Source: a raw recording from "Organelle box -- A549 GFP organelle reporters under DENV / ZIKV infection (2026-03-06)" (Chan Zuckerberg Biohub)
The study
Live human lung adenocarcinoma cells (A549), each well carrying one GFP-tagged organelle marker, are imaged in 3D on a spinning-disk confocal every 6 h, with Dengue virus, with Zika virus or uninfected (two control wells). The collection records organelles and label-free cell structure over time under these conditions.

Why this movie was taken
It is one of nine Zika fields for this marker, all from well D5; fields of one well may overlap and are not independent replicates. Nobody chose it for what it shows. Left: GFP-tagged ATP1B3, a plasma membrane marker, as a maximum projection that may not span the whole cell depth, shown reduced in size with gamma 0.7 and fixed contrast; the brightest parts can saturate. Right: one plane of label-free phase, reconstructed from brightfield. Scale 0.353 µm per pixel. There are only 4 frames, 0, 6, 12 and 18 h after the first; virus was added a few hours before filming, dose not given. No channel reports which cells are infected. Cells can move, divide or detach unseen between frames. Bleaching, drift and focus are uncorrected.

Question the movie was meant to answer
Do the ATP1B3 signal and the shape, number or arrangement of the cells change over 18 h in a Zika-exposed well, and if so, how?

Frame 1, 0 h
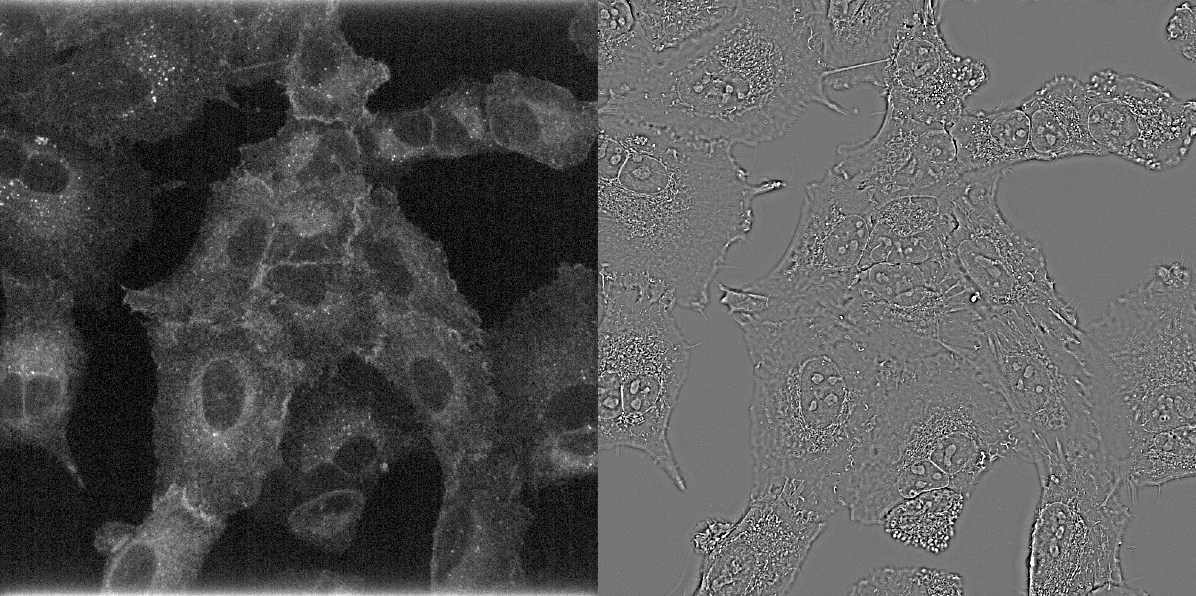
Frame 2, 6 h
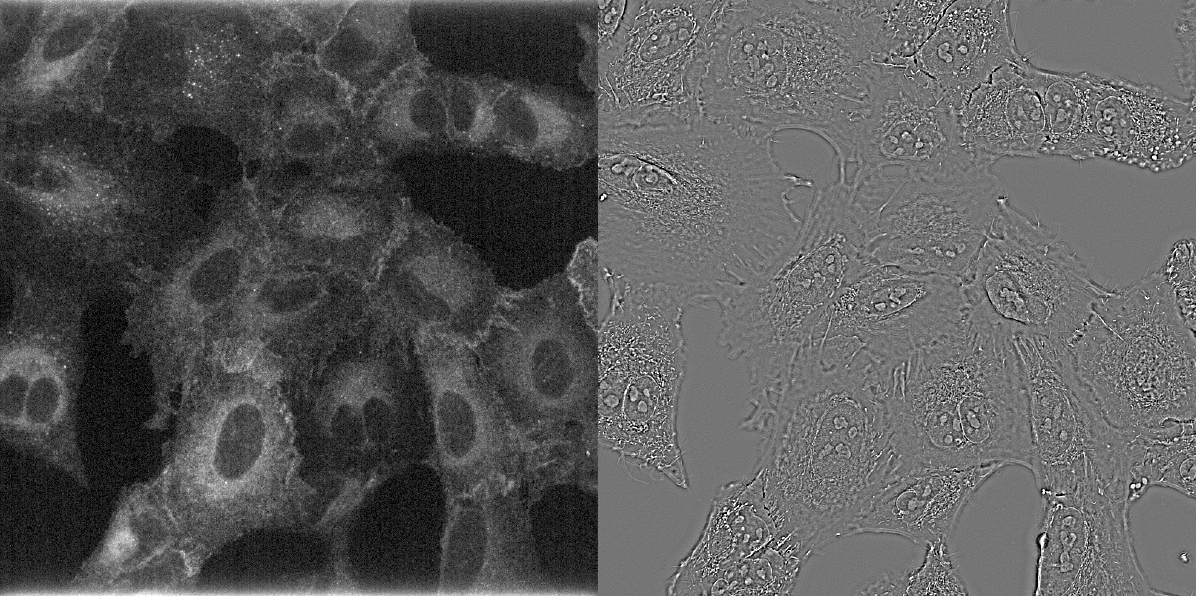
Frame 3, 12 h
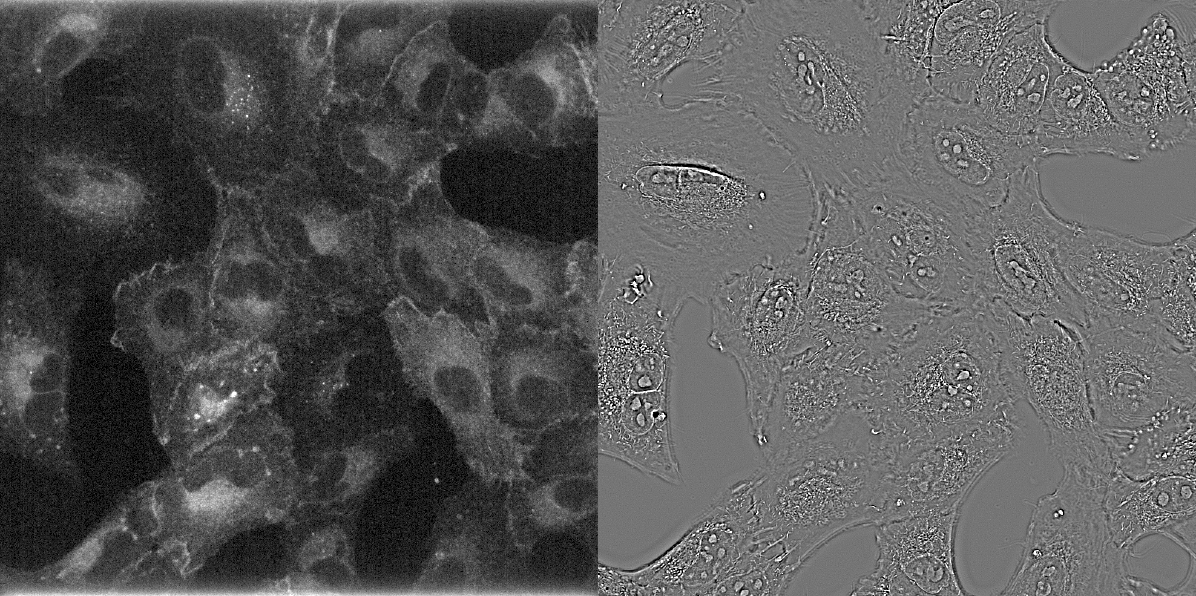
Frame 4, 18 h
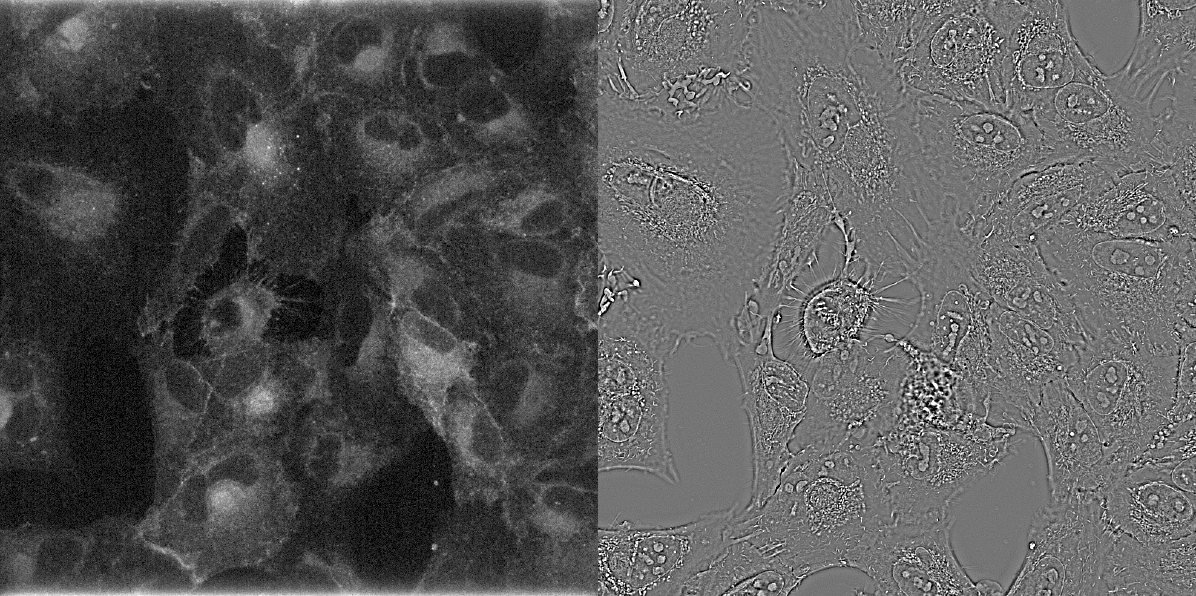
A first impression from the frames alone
Diffuse ATP1B3 haze condenses into one compact patch per cell, set against an indented nucleus. Seen: broad perinuclear haze at 6 h becomes one-sided at 12 h and forms dense rounded patches at 18 h in some cells, while neighbours lack them. Known: Zika gathers ER beside the nucleus and can deform it, and ATP1B3 matures through ER and Golgi. Inference: pump caught in remodelled ER or Golgi would form such a patch. A thicker cell centre or Golgi gathering in crowded cells could look similar. Earlier field counts rise in three Zika fields and not in three uninfected ones, but all Zika fields share one well.

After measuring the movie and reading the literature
Sodium-pump marker gathers beside nuclei in Zika-exposed cells
In the Zika and dengue wells examined, a tagged piece of the cell-surface sodium pump was found more often over 18 hours in compact blobs beside the nucleus, as expected if it sits in membranes the virus gathers, but infection itself was not marked and each virus had only one well.

The cause is untested: no channel marks infection, ER, Golgi or cell thickness, and each virus has one well. What follows is a field-level observation and an inference.

ATP1B3, a sodium-pump beta subunit, should mark mainly the cell surface, but here it also forms a haze round the nucleus. In this Zika field the haze is broad at 0-6 h and one-sided at 12 h; at 18 h several cells carry one dense rounded patch against a dented nucleus. Strict counts go 2, 2, 5, 8. Saturation, focus and bleaching do not explain it. Cells cannot be followed securely across 6 h gaps and the dents were not measured.

Across the six fields opened, strict hits at 18 h are 34 in three Zika fields, 12 in one dengue field and 0 in two uninfected fields; at 0 h they were 7, 0 and 9. One control is at least as crowded as the Zika fields. Implanted patches are recovered in 5-8 of 10 cases in the controls, so the zeros carry information.

Several results go against a clean split. The limits were set after looking; with a wider area limit the 18 h counts are 39, 14 and 9, and at the loosest setting the main field no longer separates. Controls had early hits. In phase the core is smoother than its shell in 38 of 46 hits, but there is no uninfected comparison, and a cruder texture measure went the other way in 11 of 13 main-movie patches. The maximum projection could brighten a thick cell centre; controls share it, but thickness was not measured.

The best explanation remains the flavivirus replication compartment. Zika gathers ER into one body beside a bean-shaped nucleus, with dengue doing likewise; live ER imaging shows it from 16 h; in A549 cells Zika replication vesicles and modified ER cluster on one side. Which membrane carries the GFP is inference; the beta subunit can be held in the ER under other stress. That the pump is specifically trapped is not shown: surface outlines persist by eye, and any protein with an ER pool could draw the same patch.

The record has no paper, and my limited searches surfaced no report of ATP1B3 in this compartment. Structure, timing and nuclear dent are known; the ATP1B3 view is a new case of a known kind, and may help suggest which cells in the archive are infected, once checked against viral antigen.

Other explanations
1. Crowding gathers Golgi or cytoplasm: about 8%. For: coverage rises in nearly all fields; broad one-sided haze is ordinary in uninfected cells. Against: uninfected2_8 is at least as covered (0.94) as the Zika fields (0.83, 0.92, 0.87) at 18 h, yet its strict count falls 5 to 0. Detector sensitivity there is only 5/10.
2. Thicker cell centre in the maximum projection: about 8% alone. No volume dye, so untested. Against: patches occur in spread cells, and hand-picked uninfected glow is broader on its wide side.
3. Golgi/TGN compaction or aggresome without an ER compartment: about 7% as sole cause. Golgi associates with the Zika compartment, and A549 Zika clusters have aggresome features, so it overlaps the favoured reading.
4. Well or plate effect, not virus: about 4%, not excludable. One well per virus; two virus wells agree and two control wells agree.
5. Focus, saturation or display artefact: about 1%.

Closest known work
Nearest: PMC8699624 (opened), Zika viroplasm in SNB19 cells. Same: ER condenses into one compact toroidal or spherical body beside a bean-shaped nucleus, 23% of infected cells at 12 h, 79% at 24 h; DENV2 also. Differs: ER and viral stains, other cell type; passages read do not mention the sodium pump.
PMC13288479 (opened): A549; Zika replication vesicles and modified ER gather on one side at the MTOC in a vimentin cage. Same cell line, virus and arrangement; no ATP1B3 in passages read.
PMC10754076 (opened): live ER reporter in Zika-infected HeLa; ER clusters merge into perinuclear compartments from 16 hpi; DENV too.
PMC13517270 (opened): NS3 alone makes a similar ER body; Golgi at surface or core.
PMC7073107 (opened): hypercapnia retains Na,K-ATPase beta in ER of alveolar epithelial cells; no virus.
PMC7363852 (opened): pump inhibitors block Zika replication; no beta-subunit relocalisation in passages read.
PMC8192048 (abstract only): pump maturation in ER.
Left as new: only that a live ATP1B3-GFP reporter shows a matching patch in Zika and dengue wells.

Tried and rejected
A check: disk/annulus contrast detector rejected; it picked edges and filopodia. Counts above 1.7 at 18 h: 15, 21, 19 Zika; 37 dengue; 2, 4 uninfected. At 0 h: 12, 11, 14; 7; 16, 8.
A check: loose compactness. At thr 0.65, ring 0.55: 11, 13, 18 Zika; 19 dengue; 6, 4 uninfected. At thr 0.75, ring 0.65: 18, 21, 29; 36; 17, 20, where the main Zika field no longer separates from uninfected. Whole-patch phase texture was rougher than the surroundings in 11 of 13 main-movie patches, against the smooth-core reading.
A check: size and brightness limits were tightened after seeing the data; exact counts are post hoc. A check: area limit 1600 px gives 8, 13, 18; 14; 6, 3.
A check: median half-fall radius of the 20 brightest maxima at 18 h: 10.1 µm Zika, 14.0 uninfected; 0 h 15.8 and 13.4. Maxima are not independent, so I do not rely on the p value. The under-7 µm cutoff was insensitive (implants only 0.2).
A check control: implants in uninfected frames recovered 8/10, 5/10, 8/10, 8/10.
Not done: cell segmentation, nuclear concavity, surface/patch ratio.

